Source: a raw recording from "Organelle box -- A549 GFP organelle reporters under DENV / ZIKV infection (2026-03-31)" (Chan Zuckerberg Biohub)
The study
Live human A549 lung adenocarcinoma cells, each well carrying one GFP-tagged organelle marker, are imaged in 3D every 6 h on a spinning-disk confocal in Dengue-infected, Zika-infected and two uninfected wells.

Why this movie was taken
It is one field of many in a systematic collection and was not chosen for what it shows. This is Dengue well C3 (9 fields with this marker; fields may overlap and are not independent replicates). Left: GFP-tagged EEA1, an early endosome marker, as a maximum projection that may not span the cells' whole depth, reduced in size, gamma 0.7, fixed contrast; the brightest parts can saturate. Right: label-free phase, one plane, reconstructed from brightfield. No channel reports which cells are infected. There are only 4 frames, at 0, 6, 12 and 18 h after the first; filming began a few hours after virus was added, and the dose is not given. Scale 0.352 µm per pixel. Cells can move, divide or detach unseen between frames. Bleaching, drift and focus are not corrected.

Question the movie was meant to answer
Do the EEA1-GFP signal and the cells' number, shape or appearance change over 18 h in a Dengue-infected well, and does any change differ from uninfected or Zika-infected wells?

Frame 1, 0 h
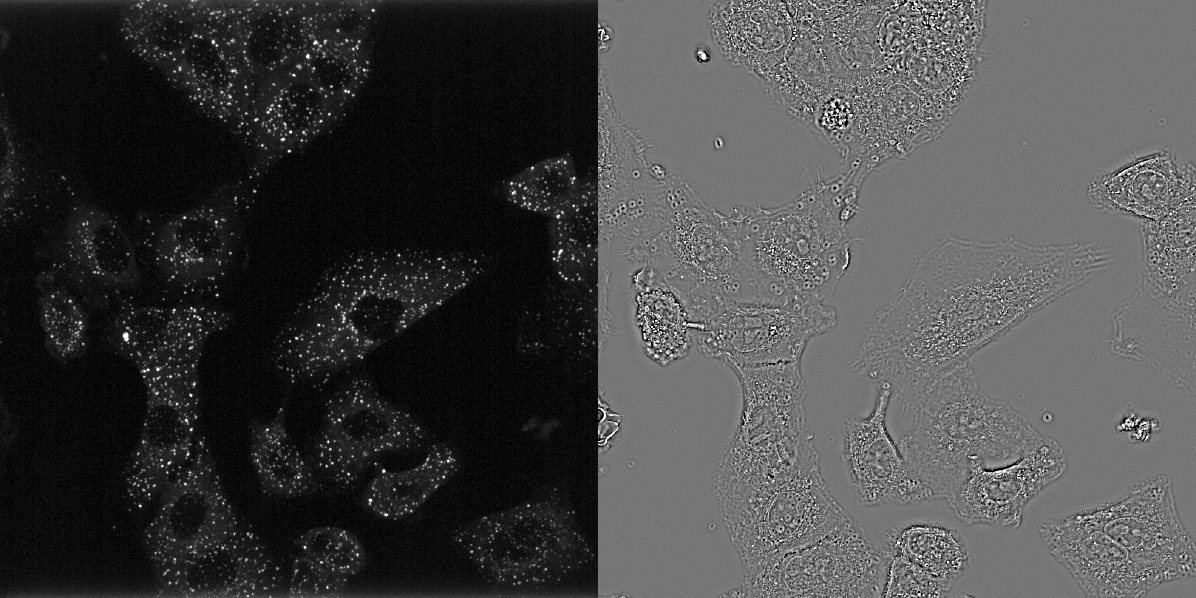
These A549 cells, flat epithelial cells of lung origin, are sorting what they take in from their surface. Incoming vesicles carry Rab5 and the lipid PI3P; EEA1 binds both and tethers the membranes so that they can fuse. Cargo is then recycled or sent on to late endosomes and lysosomes. EEA1 cycles between membrane and cytosol, so the GFP signal reports recruitment as well as endosome number.

In other work, dengue virus enters mainly by clathrin-mediated endocytosis, passes through early endosomes and usually fuses in more acidic late ones, then replicates on ER membranes. Because filming began hours after virus addition, much of the first entry has probably passed; the movie tests later effects on endosomes and cell health.

For now the endosomal system looks dispersed: most cells hold many separate EEA1 puncta throughout the cytoplasm over a faint diffuse pool, with nuclei largely excluded. Some cells concentrate puncta beside the nucleus, and one carries a much larger bright body, perhaps an enlarged endosome or a cluster. Most cells are spread, in islands or singly, with one extending a broad, tapering lamella. A few are compact and granular, including one beside the left-hand group, possibly stressed or loosely attached. Nothing here identifies infected cells.

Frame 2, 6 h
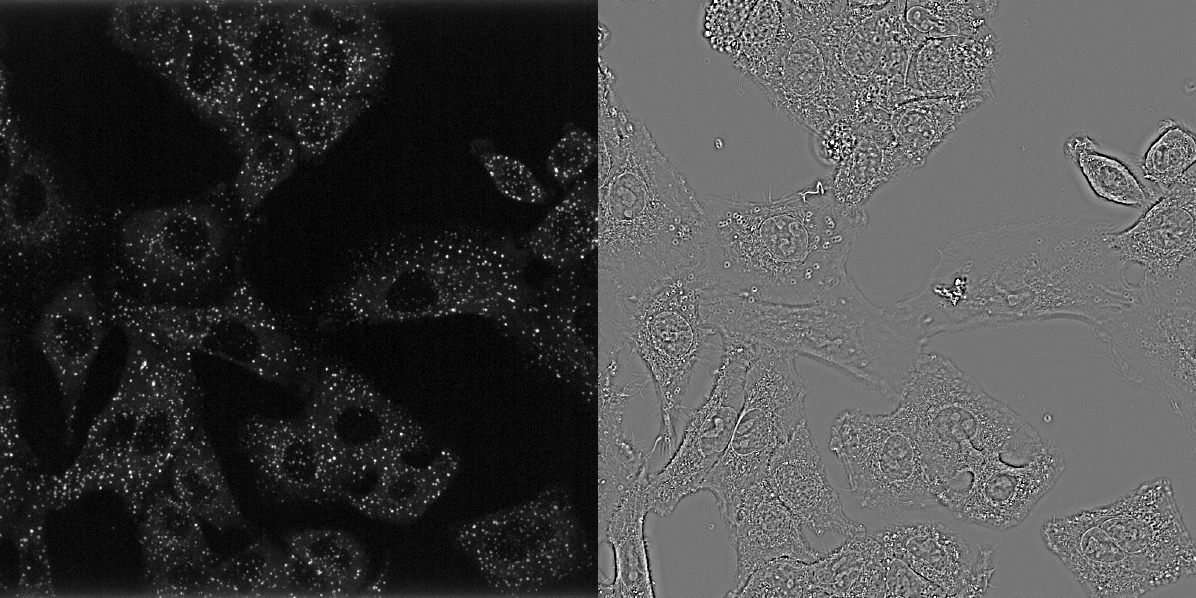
The A549 cells spent these 6 h crawling, remaking contacts and filling in substrate, their cover rising from about 57% to 69% of the field, while their early endosomes stayed dispersed. The large lamella-bearing cell seems to have moved its nucleus about 14 µm toward the right-hand group and now touches it, and the narrow cell near the centre lies broadly against its neighbours. Such movement needs adhesion turnover and actin-driven protrusion, so most cells are evidently still healthy.

EEA1 puncta keep the same density, about 5.5 per 100 µm² of cell, with no general clustering, swelling or loss to the cytosol, suggesting that Rab5/PI3P-dependent recruitment continues. The single large bright body is no longer recognisable; smaller bright ones lie nearby, so it may have split, dispersed or left with its cell.

Where the compact, granular cell sat on the left, a spread cell with a thin tail now stands. If it is the same cell, its rounding was reversible rather than a step toward death. On the right, two compact, puncta-filled cells stand where one compact triangular cell stood before; they may be its daughters, or that cell and a neighbour that has come in from outside the field. The granular body on the lower part of the upper island has not respread. None of this is specific to dengue.

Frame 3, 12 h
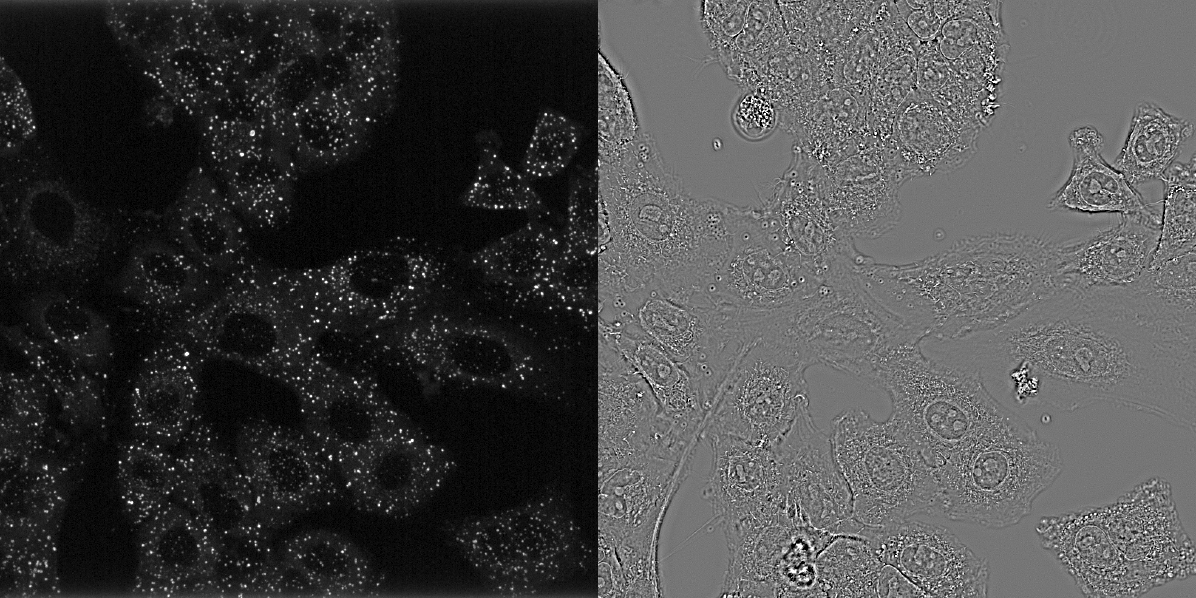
The A549 cells are still spreading and knitting into a more continuous sheet, which now covers about 77% of the field. The upper island, earlier touching the left-hand cells only at its narrow tip, joins the sheet over a broader front. The small gaps among the lower central cells have closed, while a larger patch of bare substrate beside them is now ringed by cells. The two compact cells on the right have flattened into angular shapes with their puncta intact. This argues against progressive retraction and fits respreading, perhaps after division, though no mitosis was caught.

Early endosomes remain mostly discrete and scattered, with puncta per cell area unchanged, so Rab5/PI3P-dependent EEA1 recruitment probably persists. In two large central cells, puncta are denser beside the nucleus, perhaps through dynein-driven transport or simply because the cytoplasm is thicker there. Whether these are daughters of the earlier single large cell or arrivals from next door cannot be told.

The granular body that sat on the upper island in both earlier frames is now probably the rounded one just off its edge, with only faint, diffuse EEA1-GFP and few puncta. It looks like a dying or dead cell being shed, and because it was there from the start it does not mark a new effect of dengue. A second, irregular granular body has appeared among the bottom cells. There is no field-wide cytopathic effect.

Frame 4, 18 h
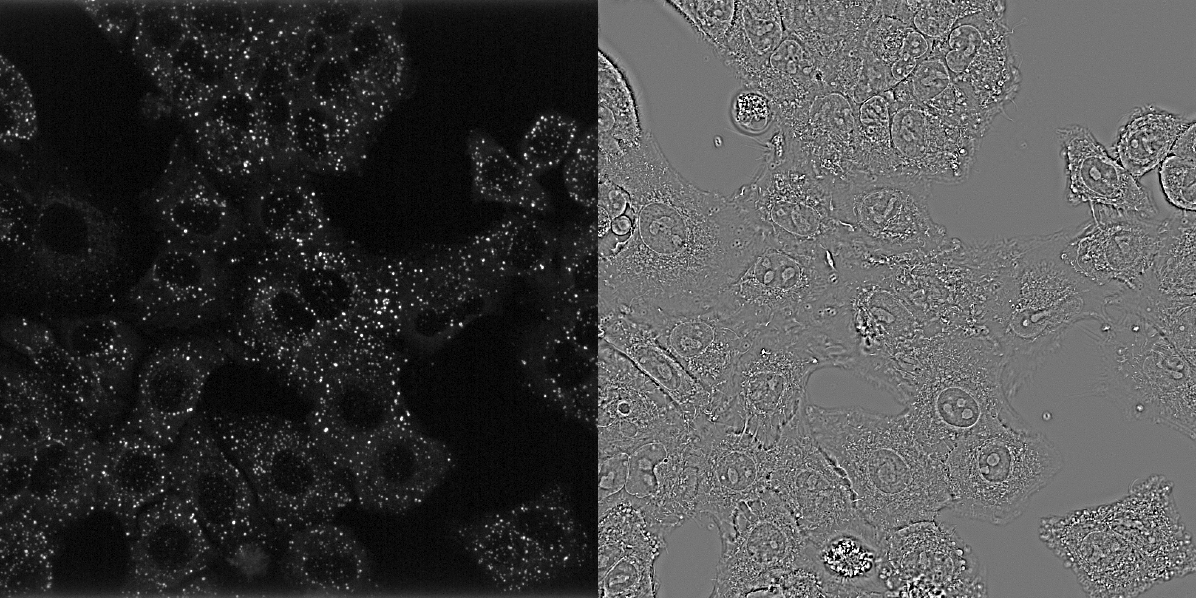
The A549 cells have rearranged again without losing their early endosome network. Two large nuclei now almost touch in the central group, while the broad cell below and to its right at 12 h has left its place, opening bare substrate. It may have contracted into the nearby cell with a narrow, bent nucleus, or crawled about 30 µm outward to become the spread cell now at the right margin; 6 h gaps prevent tracing it.

EEA1 puncta are still separate in most cells and as dense as at the start, about 5.4 per 100 µm² of cell. Among the crowded central cells they are denser and the brightest exceed those elsewhere, perhaps from endosome fusion or clustering, or simply overlap in thicker cytoplasm. One large, flat cell on the left departs from the rest: its puncta have been dimming since 6 h and are now less than half as bright as its neighbours', while the neighbours' have not faded. Less reporter, a thinner cell or weaker EEA1 recruitment would all look like this.

On the right, one of the flattened compact cells has rounded again with its puncta intact, beside another rounded cell at the margin, so shape here is not simply progressing toward spreading. The granular cell beside the upper island has not respread, and the granular body at the bottom is now rounder and carries diffuse EEA1-GFP; both are probably dying or dead. Cover has nearly levelled at about 80%, and the ringed central gap persists. Without infection labels, none of this can be assigned to dengue.

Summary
These A549 cells tether incoming endocytic vesicles with EEA1, which is recruited by Rab5 and PI3P. EEA1-GFP therefore reports how much EEA1 sits on early endosomes, and does not report virus or cargo flux. At 0 h most cells held separate puncta over a faint cytosolic pool. That arrangement persisted through 18 h, at about 5.5 puncta per 100 µm² of cell, while the cells' cover of the field rose from about 57% to 80%. By 6 h the large lamella-bearing cell had probably joined the right-hand group. By 12 h the upper island had broadened its narrow contact with the sheet, and by 18 h two central nuclei almost touched, with some larger or brighter puncta nearby. Compact cells on the right flattened by 12 h, and one rounded again by 18 h. Rounded, granular, probably dying bodies are few. One sat on the upper island from 0 h and was off its edge by 12 h; the lower one has a likely precursor at 12 h. Death is therefore not clearly increasing.

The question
This movie answers partly for change, and not for cause. EEA1-GFP shows no field-wide loss, swelling or perinuclear collapse. The brighter central puncta at 18 h are local and may reflect overlap in thicker cytoplasm. More nuclei and more covered substrate are visible at 12 and 18 h than at 0 h, although division and immigration cannot be separated. Endosomal flux could still have changed without altering this pattern.

Three uninfected fields from two wells, one Zika field and a second dengue field give a limited comparison. Cover rises in all of them, from 60–67% to 72–83%, and puncta density stays near 5–7 per 100 µm², ending slightly higher in some uninfected fields than here. That spread is no larger than differences between fields, so no dengue effect on EEA1 is shown. Granular, rounded bodies also occur in uninfected fields. One difference deserves follow-up: at 18 h a few cells in the second dengue field and the Zika field have large clear vacuoles around the nucleus, not seen in the three uninfected fields or clearly in this one. In other work Zika causes such vacuolation (PMC7508361), but a few cells in single fields cannot establish it here.

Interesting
1. In left-hand cells, most clearly at 0 and 6 h, round vesicles are distinct in phase but lack EEA1-GFP rims; the signal on them is no higher than in cytoplasm nearby. They could be lipid droplets, late compartments or macropinosomes that have lost EEA1. Similar vesicles in an uninfected field at 0 h argue against a dengue effect. I am moderately sure of the mismatch, since phase is one plane and EEA1 a projection. Test with lipid dye, LAMP1 and dextran uptake.

2. A large left-hand cell has puncta that dim from 6 to 18 h, to less than half the brightness of its neighbours', which do not fade, so bleaching alone is unlikely. It may express less reporter, be flattening, or have less PI3P or Rab5 activity. The contrast is clear but its cause is not. Test with endogenous EEA1, Rab5 and a PI3P probe, plus dengue NS3 or dsRNA staining to see whether it tracks infection.

3. The isolated lower-right unit barely moved or changed outline in 18 h while other cells migrated, yet it grew steadily more granular, with beads along its margin. It seems to hold two nuclei, so it may be a daughter pair or a binucleate, perhaps arrested cell. Beaded margins also occur in uninfected fields, so this need not be viral. Confidence is moderate for immobility and low for cause. Test with nuclear and membrane labels, EdU, and imaging every few minutes.

